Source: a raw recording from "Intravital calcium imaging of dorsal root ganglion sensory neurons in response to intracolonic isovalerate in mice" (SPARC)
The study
The authors image sensory neurons in the intact L6 dorsal root ganglion, exposed by laminectomy, of isoflurane-anaesthetised male and female NaV1.8-GCaMP6s mice. They test whether isovalerate (200 μM), given into the colon through a rectal catheter, changes neuronal activity, and whether serotonin signalling is involved, using the 5-HT3 receptor antagonist alosetron as pretreatment in a separate group.

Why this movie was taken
It is one recording of many, made to compare activity at baseline and after the enema, across sexes and treatments. This mouse is in the group without alosetron. Grey is GCaMP6s in NaV1.8 neurons, brighter when calcium rises. Single confocal view, 433 frames, about 1 s apart, from 0 to about 439 s; 1.66 µm per pixel (field about 850 µm wide). Lightly smoothed, gamma 0.7, one contrast for the whole movie, so brightness cannot be compared between movies. Movement is not corrected. The enema time and the protocol step covered are not recorded, so the file may or may not include the stimulus; it may be uneventful.

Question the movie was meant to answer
Does calcium in the ganglion neurons change during the recording, in which cells, when, and with what time course?

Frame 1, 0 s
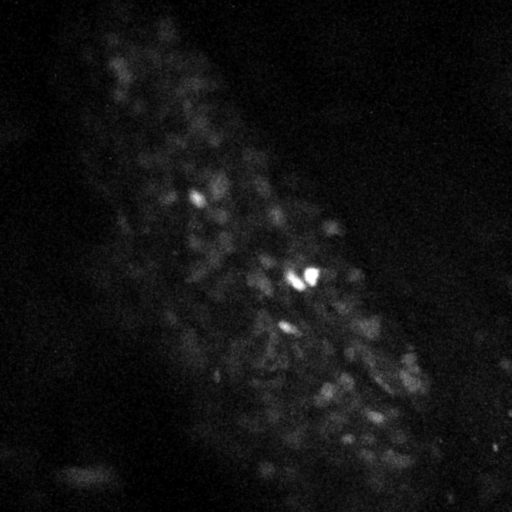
The L6 dorsal root ganglion houses the cell bodies of sensory neurons, each sending one axon branch to the periphery and another to the spinal cord. NaV1.8 marks mostly nociceptors, and some of those at this level innervate the distal colon. When such a neuron fires, spikes that reach the soma open voltage-gated calcium channels; GCaMP6s binds the calcium and brightens, typically within a second or so, then fades over seconds as calcium is pumped out. The experiment asks whether isovalerate, a bacterial branched-chain fatty acid, excites these afferents from the colon lumen. In other work it activates enterochromaffin cells, which release serotonin onto 5-HT3 receptors on nerve endings.

Here the ganglion appears largely quiet: most somata, roughly 20–35 µm across, show only weak GCaMP6s fluorescence, as expected for resting neurons under isoflurane. A few stand out, notably two adjacent neurons at mid-ganglion and two more isolated ones nearby. They may be firing spontaneously, but they could equally hold chronically raised calcium, for example after surgical damage, or simply express more sensor or lie closer to focus. One frame cannot separate these; a transient rise and decay would indicate activity, whereas steady brightness would leave the cause open.

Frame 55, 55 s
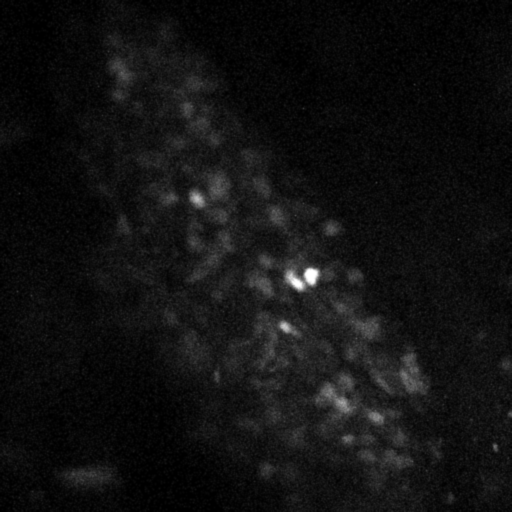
Two previously dim neurons fire in close succession while most of the ganglion stays quiet. One soma, toward the ganglion's opposite edge from the bright mid-ganglion pair, starts to rise at about 44 s, peaks near five times its resting signal at 46 s, halves in about 3 s and is nearly back by 55 s. That course in one small soma, with its neighbours unchanged, fits a brief burst of spikes followed by calcium clearance better than tissue movement. A second neuron, beside the dim cluster farther along the ganglion and some 280 µm away, starts at about 49 s, climbs unevenly to a peak at 53 s and is still raised at 55 s, as several bursts in a row would produce. A third, near the other end, brightens by roughly 60% between 50 and 55 s.

With onsets seconds apart, these probably reflect independent firing, either spontaneous or driven by each cell's own receptive field. Without the enema time, it cannot be tied to isovalerate. The four neurons bright from the start show no transient, only a slow slip in signal, largest in the isolated one, which favours sustained calcium or high sensor content over isolated bursts, though continuous firing remains possible.

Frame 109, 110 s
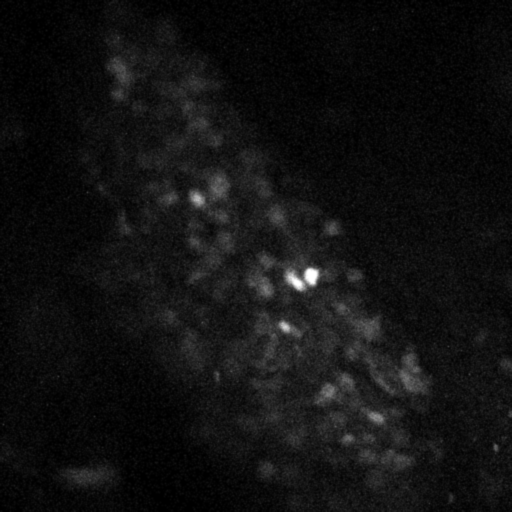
A set of scattered neurons fires together at 86–88 s, the first shared event of the recording. About ten somata spread over roughly 600 µm of ganglion raise their calcium within about 2 s. The strongest, a small soma just beneath the bright mid-ganglion pair, reaches about seven times its resting signal and halves in about 3 s. One on the pair's other side, one near the isolated bright neuron and several toward the ganglion's dim-cluster end rise by half to one and a half times and fade within about 10 s. Other somata between them keep their brightness and the tissue does not shift, so movement is a poor explanation. Onsets this tight across such a distance, with few cells touching, point to a common drive, perhaps a visceral contraction or other peripheral input, or a sympathetic or vascular influence in the ganglion; nothing here separates these or identifies the enema.

Single-cell activity surrounds it. The neuron beside the dim cluster clears its calcium by about 60 s, and a soma next to the elongated bright neuron below the pair rises alone at about 95 s, peaks at 98 s and has faded by 110 s. The persistently bright neurons show no transient.

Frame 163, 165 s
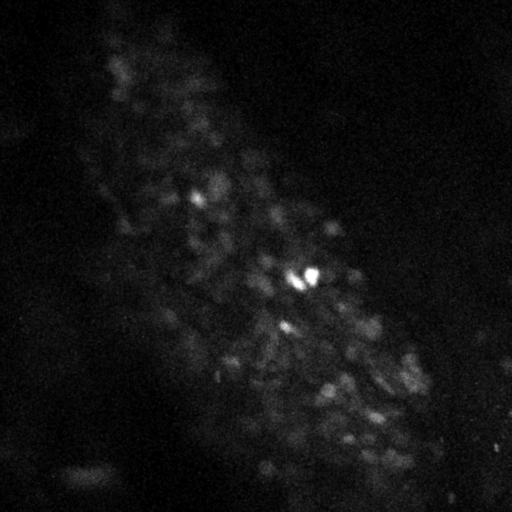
A second shared event passes through the ganglion at about 131 s. Within about 2 s calcium rises in some six somata spread over roughly 500 µm: a cell beside the far dim cluster, at over three times its resting signal, another up the ganglion from the bright pair at about four times, the soma beneath the pair, at about five times, and weaker ones. The soma beneath the pair, the one near the isolated bright neuron and the one at the far cluster also took part at 87 s, but other participants differ, so this is a brief common drive reaching a partly changing set rather than a fixed circuit. The remaining somata hold their brightness, which argues against movement.

Two neurons near the margin, on the side away from the bright pair, behave more slowly. One steps up to about twice its resting signal at 115–116 s and holds that level for some 45 s. Another, about 120 µm along, starts at 147–148 s and keeps fluctuating well above rest through 165 s. Plateaus this long need continued calcium entry, probably repeated spiking, or slow clearance. A single soma elsewhere peaks alone at 151 s. A shared drive could arise in the gut, but nothing here links it to isovalerate.

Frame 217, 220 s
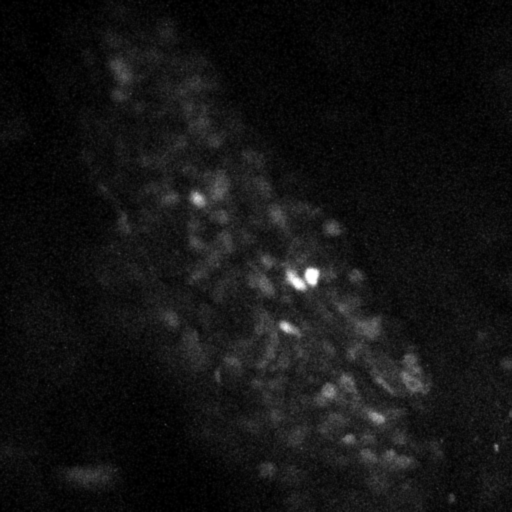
The neuron near the ganglion margin is in a long bout of activity rather than a short burst. Already raised before 165 s, its calcium climbs in steps to a peak near 176 s, at about five times rest, falls unevenly to about 203 s, jumps again to about four times rest at 206 s and is close to rest by 220 s. GCaMP6s transients elsewhere in this ganglion halve in 2–3 s, so about a minute of elevation implies continued calcium entry, probably from repeated spiking, though slow clearance or release from internal stores could contribute. The sharp second rise is a separate bout.

Other neurons fire singly. The cell beside the dim cluster, active at 53 s, flares again at 197–204 s, and the soma beneath the bright pair follows at 201–211 s, peaking at 204 s. A small neuron near the ganglion's other end pulses at 171 and 213 s. Onsets at about 197, 201 and 205 s in three separate cells are close but staggered, so chance succession remains sufficient. Neighbours hold position, so focus drift is unlikely as the cause. Neither target organs nor a link to isovalerate can be established here.

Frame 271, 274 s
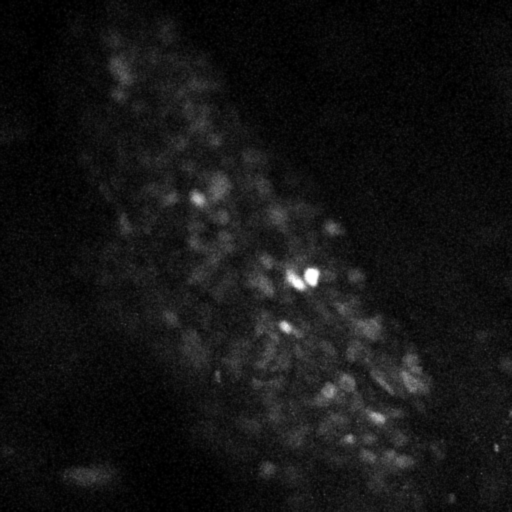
The ganglion returns to sparse single-cell firing: between 220 and 274 s several neurons show modest transients, but no group rises together. A soma against the larger cell beside the isolated bright neuron about doubles its signal at 232 s. Another beside the bright pair pulses at 236 s, a small cell near the far end stays raised from 251 to 262 s, and the soma beneath the pair fires weakly at 254 s. Near the margin, the soma that held a plateau earlier now pulses at about 250, 259 and 267 s, so its sustained discharge has broken into separate bouts. The larger marginal neuron does not flare again, so its episode has ended and calcium pumps and exchangers have brought it back near rest.

A slow change runs beneath these events. The signal across the ganglion has crept up by about a quarter since 60 s, and the elongated neuron below the pair has risen with it, while the mid-ganglion pair is too close to saturation to judge. Resting calcium could be rising everywhere, but a slow focus change or brightening of the preparation would look the same. Without the enema time, neither the firing nor the creep can be read as a response to isovalerate.

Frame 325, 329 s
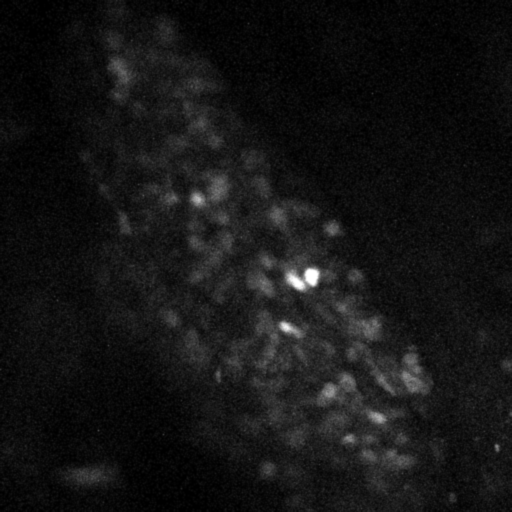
Two quiet neurons fire in quick succession, repeating an earlier pairing. The soma alone between the bright mid-ganglion pair and the opposite margin starts at about 308 s and peaks at 309 s; the neuron against the dim, adjoining somata farther along, roughly 280 µm away, starts at about 310 s and peaks at 313 s at nearly seven times rest. Both are near background by 320 s. They occupy the same places as the cells active at 46 and 53 s, in the same order, with the lag shortened from about 5 to 2–3 s. A shared input reaching one before the other could do this, but the second also fired without the first near 199 s, and two pairings can arise by chance.

Other activity is single: the soma beneath the bright pair pulses at 291 s, one by the far dim cluster at 293 s, and the pulsing marginal soma at about 295 and 317 s. The larger marginal neuron rises weakly from 322 s.

The tapered end of the elongated neuron below the pair brightens from about 280 to 330 s while its bright part holds steady, so this end may be a separate overlapping cell with its own calcium. No wider recruitment follows, so a ganglion-wide response to isovalerate is not evident.

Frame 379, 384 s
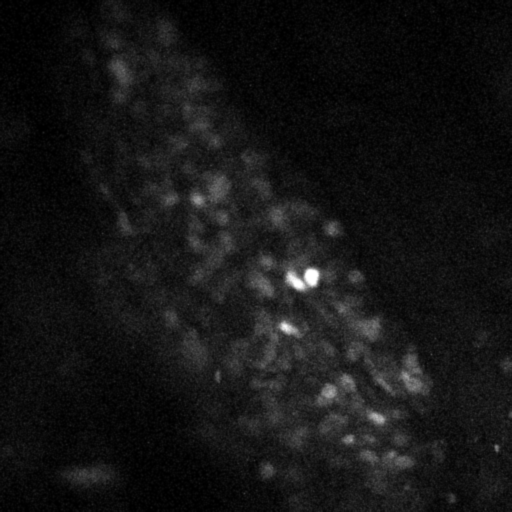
Sparse single-cell firing continues from 329 to 384 s with no shared event. A soma toward the isolated bright neuron's side of the ganglion more than doubles its signal at 340 s and clears within about 4 s. One of the somata beside the bright pair pulses at 347 and 375 s, and a small neuron near the ganglion's far end rises more than fourfold at 378 s. Near the margin, the larger neuron has a weak rise at 331 s, its neighbour closer to the edge flickers between 354 and 368 s, and the pulsing soma beyond them fires again at about 362 s. Neither of the two cells that fired in succession near 310 s flares again, so that pairing did not begin a sustained discharge.

The mid-ganglion pair keeps its signal, although cells this near saturation could hide small changes. The isolated bright neuron farther along loses about a fifth of its signal across this interval, continuing a decline that began near 265 s, while the larger soma beside it stays level. Its calcium may be falling, though a slow focus change that takes this one cell out of plane is at least as likely. Independent firing fits best, and the recording still cannot say whether isovalerate was present.

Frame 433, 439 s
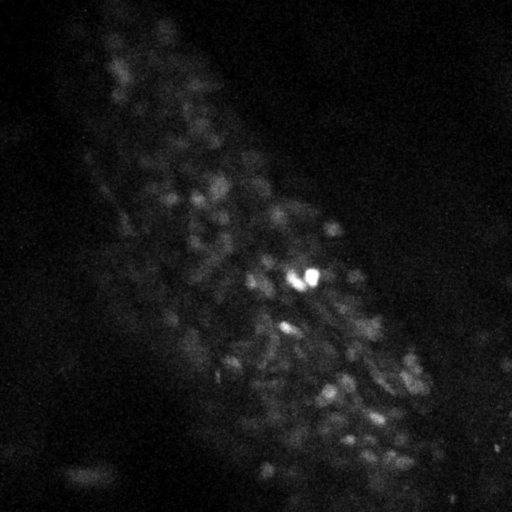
A neuron near the ganglion margin, on the side away from the bright mid-ganglion pair, enters a prolonged episode of raised calcium. After a small rise at 393–395 s it jumps at 402 s, peaks at about 406 s near five times rest, then declines in steps, with small new rises near 418, 426 and 438 s. Elevation this long exceeds one burst's decay, so repeated spiking is likely, though slow clearance could contribute. It sits where the neuron active from 147 to about 215 s sat, so that cell fires in recurrent bouts.

A soma about 55 µm away, closer to the margin, roughly doubles its signal from 410–411 s and fades by 423 s. It starts 8–9 s after its neighbour, as that cell is already declining, so fast coupling between them is unlikely; separate firing or a slow influence remains possible. The pulsing soma farther along the margin has its own bout from about 386 to 404 s. At 435 s a separate neuron, next to the dim soma beside the bright pair, lights up and is still climbing when the recording stops; two others rise slightly at about the same time.

Activity stays confined to a few cells, with no ganglion-wide recruitment. Without the enema time, an isovalerate effect can be neither shown nor excluded.

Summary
Sensory neurons in the L6 ganglion relay signals from the periphery to the spinal cord. Spikes reaching the soma open calcium channels, GCaMP6s brightens, and the signal fades as calcium is cleared. In this recording most NaV1.8 neurons stayed near rest, while about 40 somata showed at least one transient, most of them brief and single. Twice, scattered cells fired together: about ten within 2 s at 86–88 s, over some 600 µm, and about six at 131–132 s, over some 500 µm. Three took part in both. Between these, cells fired singly at many times, including 46, 53, 98, 151, 199, 204, 232, 340 and 378 s; two that fired in sequence at 46 and 53 s did so again at 309 and 313 s. One marginal neuron had long bouts, from 147 to about 215 s and from 402 s to the end, and another pulsed repeatedly after a plateau from 115 to about 160 s. The mid-ganglion pair and the neuron below it stayed bright throughout, which fits sustained calcium or high sensor content. No ganglion-wide recruitment was seen.

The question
Mostly answered for the time course. Calcium changes in a minority of neurons, with onsets resolved to about 1 s. Typical transients rise in 1–3 s and halve in 2–3 s; the marginal cells show slower episodes of tens of seconds. Two shared onsets, at 87 and 131 s, exceed what independent firing at this rate would give. The diffuse signal also crept up by about a third after 60 s, which could be resting calcium or a change in focus or background. Whether isovalerate caused any of this is not answered: the enema time is unknown, no target organ is identified, and brief multi-cell events also occur in other recordings of this dataset, including one from an alosetron-treated mouse. Near-saturated cells could hide changes.

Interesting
1. Scattered neurons fire together at 87 and 131 s. I am confident of the synchrony, not of its cause. Visceral contraction, another peripheral input or the enema could drive it. In other work, clustered firing of adjacent neurons after nerve injury was triggered by vessel movement in the ganglion and was not seen in uninjured sham mice (PMC12140901); here the cells are widely spaced. Colonic and bladder pressure recorded alongside, logged enema times and lidocaine on the nerve, which silenced peripheral spontaneous firing elsewhere (PMC11017743), would test this.

2. Marginal neurons fire in recurrent bouts. One has two long episodes with onsets about 255 s apart; another, about 120 µm away, pulses some ten times from 210 s at irregular intervals of roughly 10–35 s. Rhythmic organ contractions or intrinsic bursting could do this. A third, beside the first, brightens 8–9 s after it at 410 s, so fast coupling is unlikely, although colonic inflammation raises neuron and glial coupling in other work (PMC4602093). Longer recordings with organ pressure and retrograde labelling would help.

3. The isolated bright neuron loses about half its signal overall, mostly after 265 s, while the larger soma beside it does not. Its calcium may be recovering from surgical disturbance, or its firing declining. Confidence is low, because focus drift or uneven bleaching could do the same. A calcium-insensitive second fluorophore and z-stacks would separate these.

